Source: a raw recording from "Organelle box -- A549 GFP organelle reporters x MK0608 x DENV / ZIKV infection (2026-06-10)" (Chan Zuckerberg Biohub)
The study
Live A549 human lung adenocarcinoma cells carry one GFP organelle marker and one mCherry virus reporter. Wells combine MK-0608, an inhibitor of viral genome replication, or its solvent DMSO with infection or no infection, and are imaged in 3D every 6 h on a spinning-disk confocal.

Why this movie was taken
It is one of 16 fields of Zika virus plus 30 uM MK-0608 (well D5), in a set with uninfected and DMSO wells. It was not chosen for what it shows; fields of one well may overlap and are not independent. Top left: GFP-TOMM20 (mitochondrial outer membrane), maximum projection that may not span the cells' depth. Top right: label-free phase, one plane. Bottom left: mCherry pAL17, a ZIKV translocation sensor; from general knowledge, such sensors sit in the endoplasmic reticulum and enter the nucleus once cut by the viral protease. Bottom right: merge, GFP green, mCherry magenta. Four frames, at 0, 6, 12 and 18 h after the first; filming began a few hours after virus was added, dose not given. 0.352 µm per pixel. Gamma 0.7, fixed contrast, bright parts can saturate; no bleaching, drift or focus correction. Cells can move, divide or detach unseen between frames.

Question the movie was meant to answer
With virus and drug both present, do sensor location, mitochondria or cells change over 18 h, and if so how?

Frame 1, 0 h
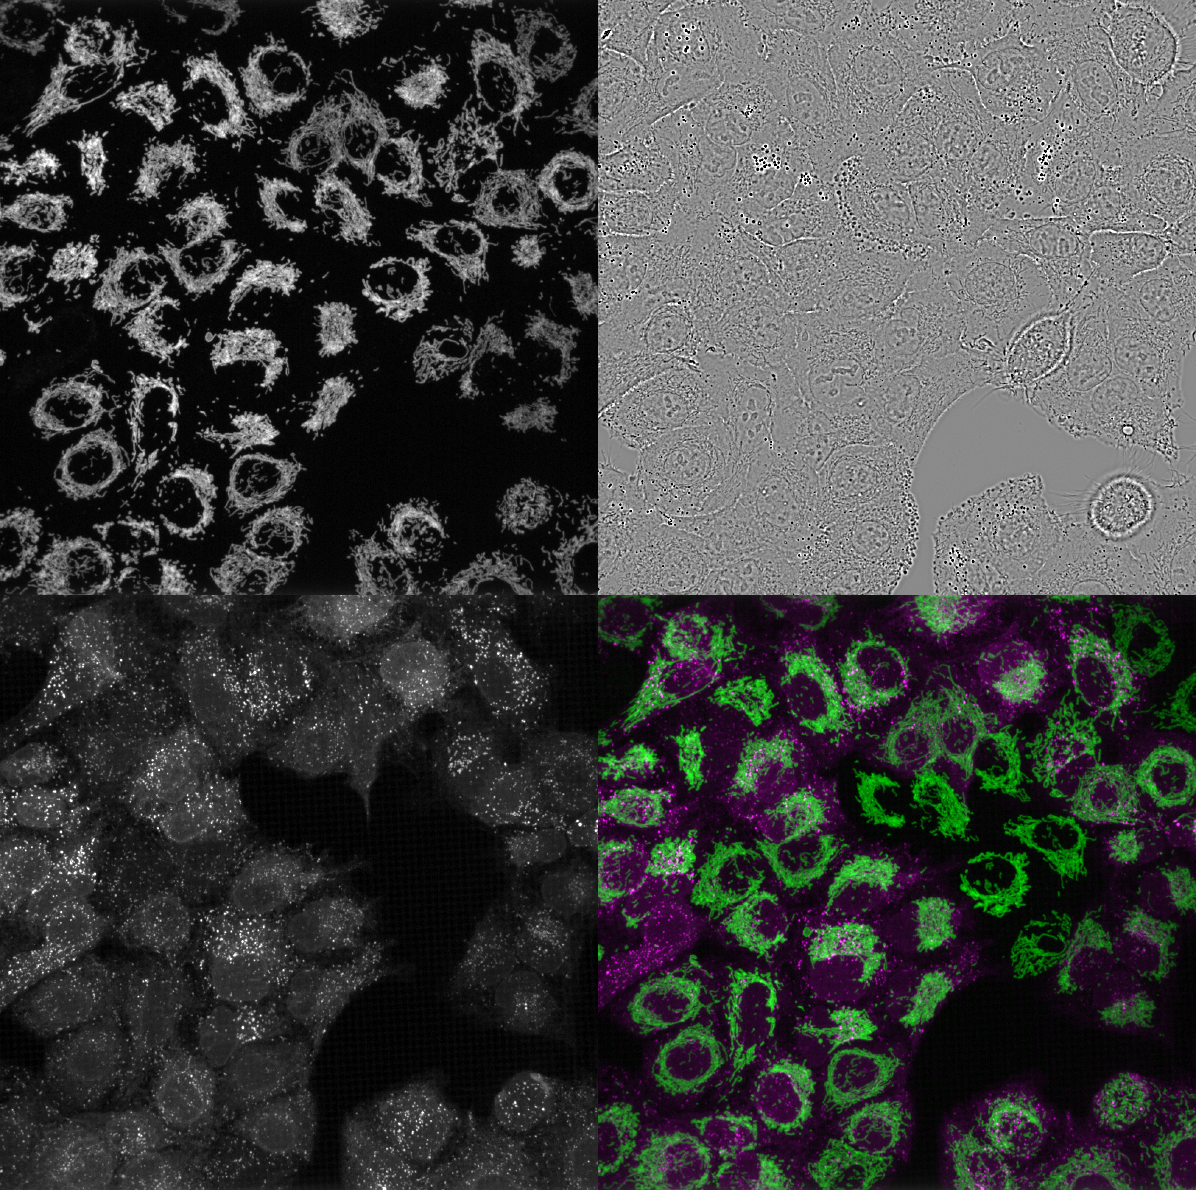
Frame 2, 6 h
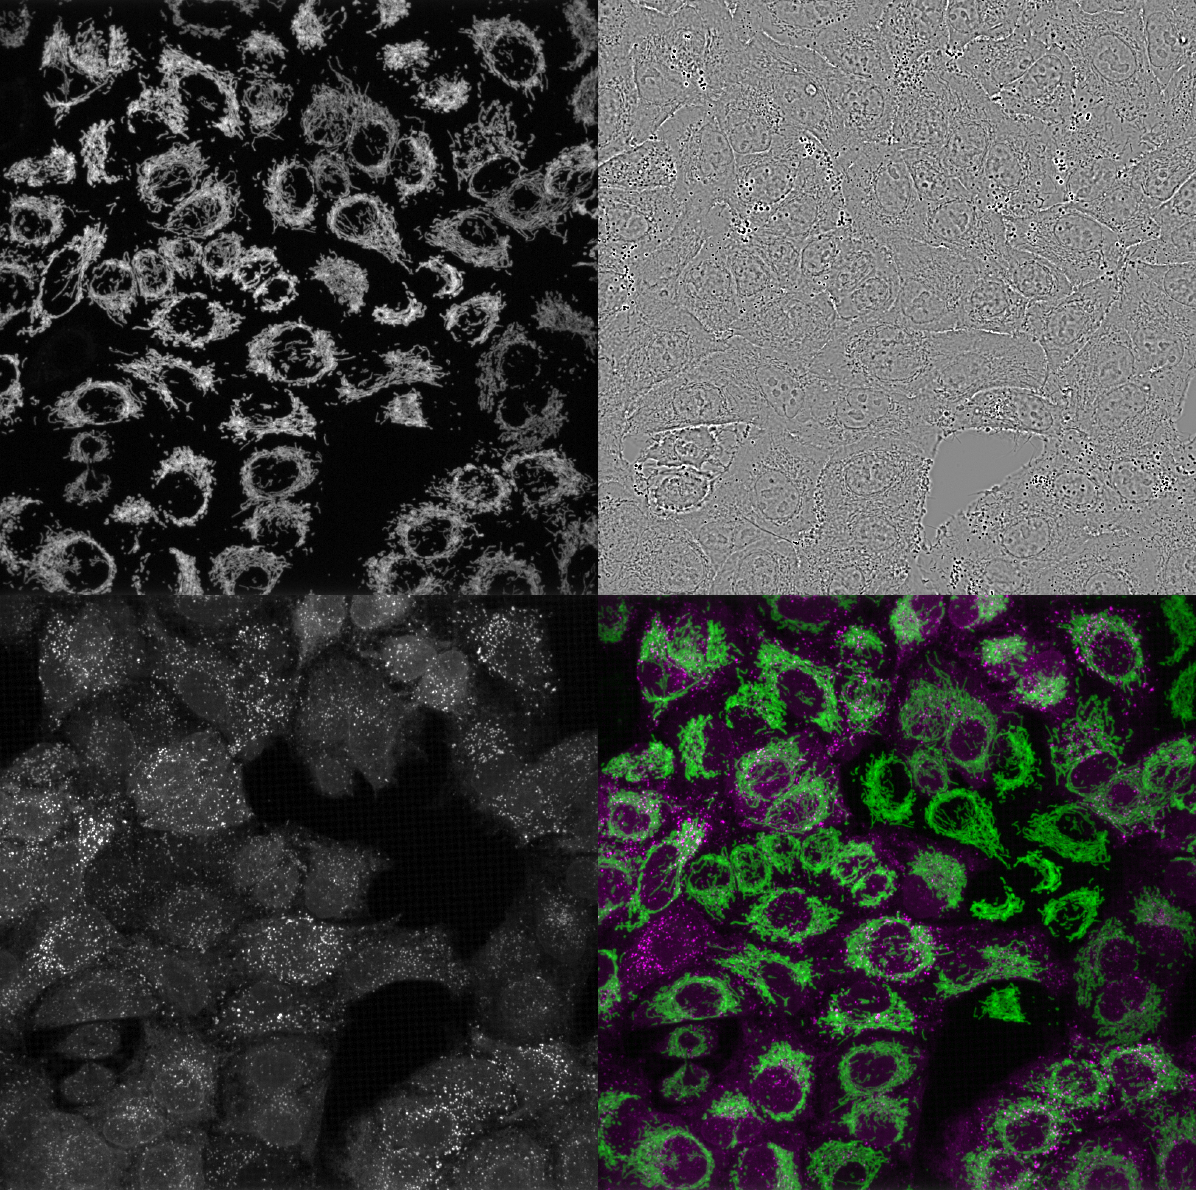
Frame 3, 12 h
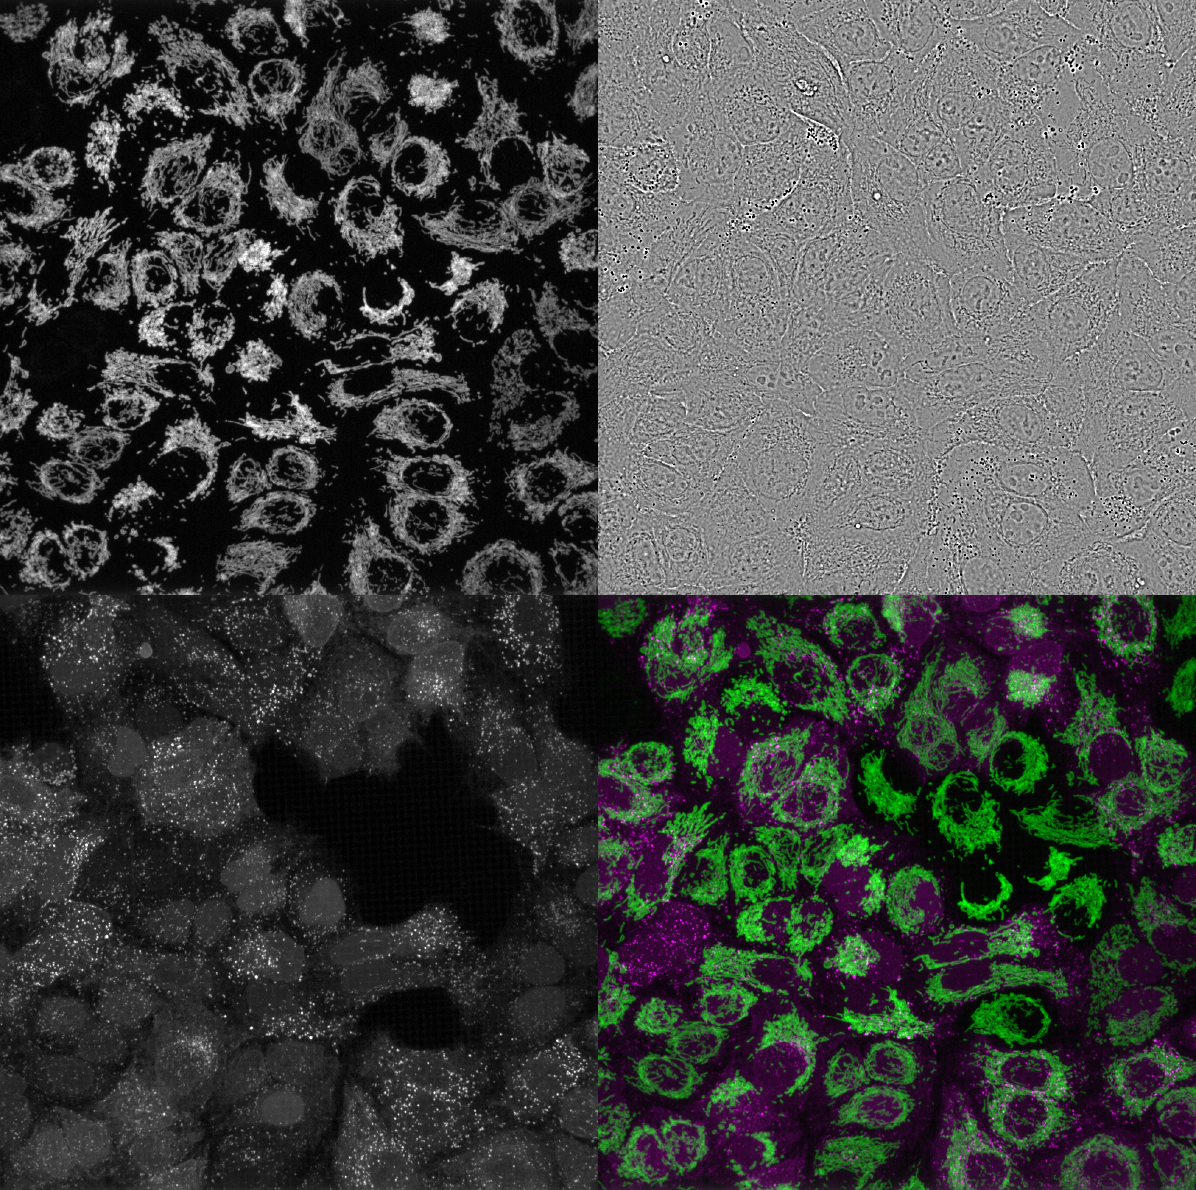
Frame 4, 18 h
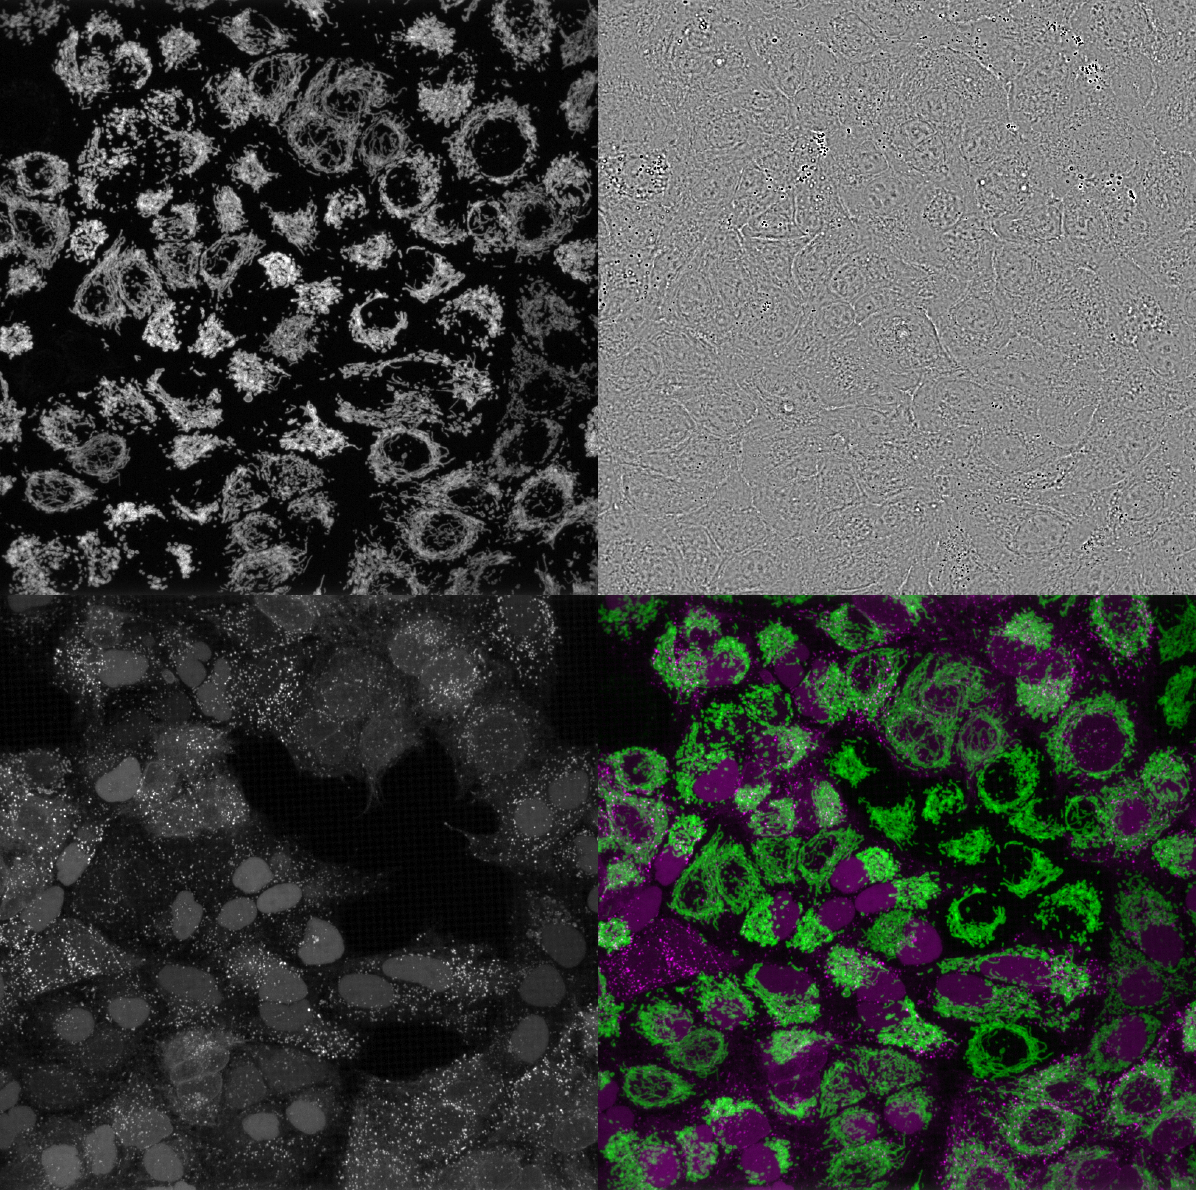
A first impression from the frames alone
Nuclear sensor breaks through late and steeply despite 30 µM MK-0608. Seen: sensor-filled nuclei rise from about 1 to 5 to 27 at 6, 12 and 18 h, and are still rising at the end. The notes give 9, 37 and 40 for one infected DMSO field, and no bright nuclei in three uninfected fields. Inference: the drug seems to postpone reporter cleavage more than it reduces the share of cells that reach it. The roughly fivefold step per interval resembles a delayed curve rather than a low plateau. Possible causes are slow or partial conversion of the nucleoside to its triphosphate in A549 cells, residual replication, protease made from incoming genomes, slowly accumulating cleaved reporter, or a second round of infection.

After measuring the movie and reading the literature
Zika sensor switches on late despite antiviral drug
With 30 µM of the antiviral MK-0608 present, the Zika sensor still filled about half of the scored nuclei by 18 hours, later than without drug and in fewer cells (50 of 107 against 72 of 100), but the films end too early to tell a delay from a lasting reduction.

What could not be tested comes first: viral RNA and protease were not measured, there is one well per arm, neither virus dose nor time of drug addition is given, and filming stops at 18 h. The cause is therefore inferred.

The sensor stays outside the nucleus until the Zika protease cuts it (general knowledge; principle published). In the main field, infected and treated with 30 µM MK-0608, almost no nuclei are filled at 0 and 6 h, a few at 12 h and about thirty at 18 h. A detector gave 0/1/4/17, 0/1/2/11 and 2/1/2/8 at 0/6/12/18 h in three treated fields, 3/8/26/41 and 5/6/16/20 in two DMSO fields, and a flat 2/1/2/1 in one uninfected treated field. Treated fields at 18 h match DMSO counts about 10 h earlier, with a wide spread between fields (3 to 10.6 h for the main field).

Raw counts exaggerate the reduction. Among hand-picked sensor-positive nuclei at 18 h, 50 of 107 were converted in two treated fields, 72 of 100 in two DMSO fields and 0 of 27 in the uninfected treated field. So the drug alone did not move the sensor there, and the treated share was about 0.65 of the DMSO share.

Two parts of the reading need trimming. The steep step is partly a threshold effect: twelve nuclei chosen as converted at 18 h already had a median ratio of 1.74 at 12 h, rising to 3.12. And 'postpones more than it reduces' is undecided: the share is lower at 18 h, yet still rising.

The sensor panel's projection is unstated, but overlap would weaken the nuclear contrast, not create it; total signal is steady, saturation slight, and the uninfected field shows no change under the same processing.

The best explanation is incomplete inhibition. The nearest paper opened finds this drug, at 10, 30 and 90 µM, reducing Zika replication in liver-type cells without stopping it. In Vero cells it lowered RNA by 1.7 log10 at 22 µM, though the same study saw antigen almost completely blocked at 11 µM, which goes against so much breakthrough here. Protease from incoming genomes remains a live rival, supported by the dimmer brightest nuclei. Converted nuclei cluster weakly (p=0.02 and 0.10), which leaves local spread or sister cells open.

Residual replication under this drug is known. What is left as new is the per-cell timing in A549, from one well, and that is modest. Longer filming of several wells with viral RNA measured alongside would separate delay from reduction.

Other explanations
1. Protease from incoming genomes, or slow build-up of cleaved sensor, with little replication (about 0.15). For: gradual filling before 18 h, and the brightest nuclei are dimmer (90th percentile 154-204 in drug fields, 303-308 in DMSO). Against: the rise is concentrated at 12-18 h rather than steady from 0 h. Not excluded, as a threshold can imitate acceleration.
2. Second round of infection from early-infected neighbours (about 0.08). For: converted nuclei neighbour one another more than by chance in D5_8 (30 joins against 20.9 expected, p=0.02) and weakly in D5_1 (56 against 48.8, p=0.10). Against: almost no converted source cells at 6 h. Sister cells or shared local conditions explain clustering equally well.
3. Well effect: different virus dose, cell density or position (about 0.1 as main cause). One well per arm; cannot be tested. Drug fields hold more cells than C5_3.
4. Drug alone moves the sensor. Not seen in the one uninfected drug field: 0/27 nuclei at 18 h.
5. Focus, bleaching, projection or display artefact (about 0.02). The sensor panel's projection is not stated. Overlap of a nucleus with cytoplasm would lower, not create, a high nuclear/surround ratio. Cell rounding or flattening could shift ratios, but the uninfected field, handled identically, stays at median 1.04.

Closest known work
Nearest: PMC6300258 (passages read). Same drug and virus, tested at 10, 30 and 90 µM; replication falls with dose but is 'not completely inhibited' and continues over time. Differs: liver-type cells, RNA endpoint.
PMC4862633 (passages read): same drug and virus; 1.7 log10 RNA reduction at 22 µM, EC50 1.3-20 µM by assay, antigen almost completely blocked at 11 µM; delays disease in mice. Differs: Vero, population endpoints.
PMC5850402 (passages read): same sensor principle in A549; Zika translocation first at 9.5 h, fraction rising to 28 h, then flat. Differs: no drug in the passages read.
PMC9640912 (passages read): ER-held sensor, dengue, from about 8 h. No drug comparison in the passages read.
PMC12928577 (passages read): MK-0608 active against dengue in A549, fixed endpoint at 24 h.
PMC8100109 (passages read): single-cell poliovirus dynamics under 2'-C-methyladenosine; a different virus family.
Left as new: only the time-resolved, per-cell view of this drug with a Zika sensor in A549, from one well.

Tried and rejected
First detector took puncta clusters and small whole cells for nuclei (8-22 'positives' with ratio of 2 or more per frame in the uninfected drug field); discarded. The second misses lobed and touching nuclei: 17 against about 33 by eye in D5_1 at 18 h. It misses them in both arms, possibly unequally, and gives the larger drug effect (0.39 against 0.65 by hand-picked fraction). The neighbour test gave only weak clustering. A share of converted cells over time was not measured; fractions exist at 18 h only.

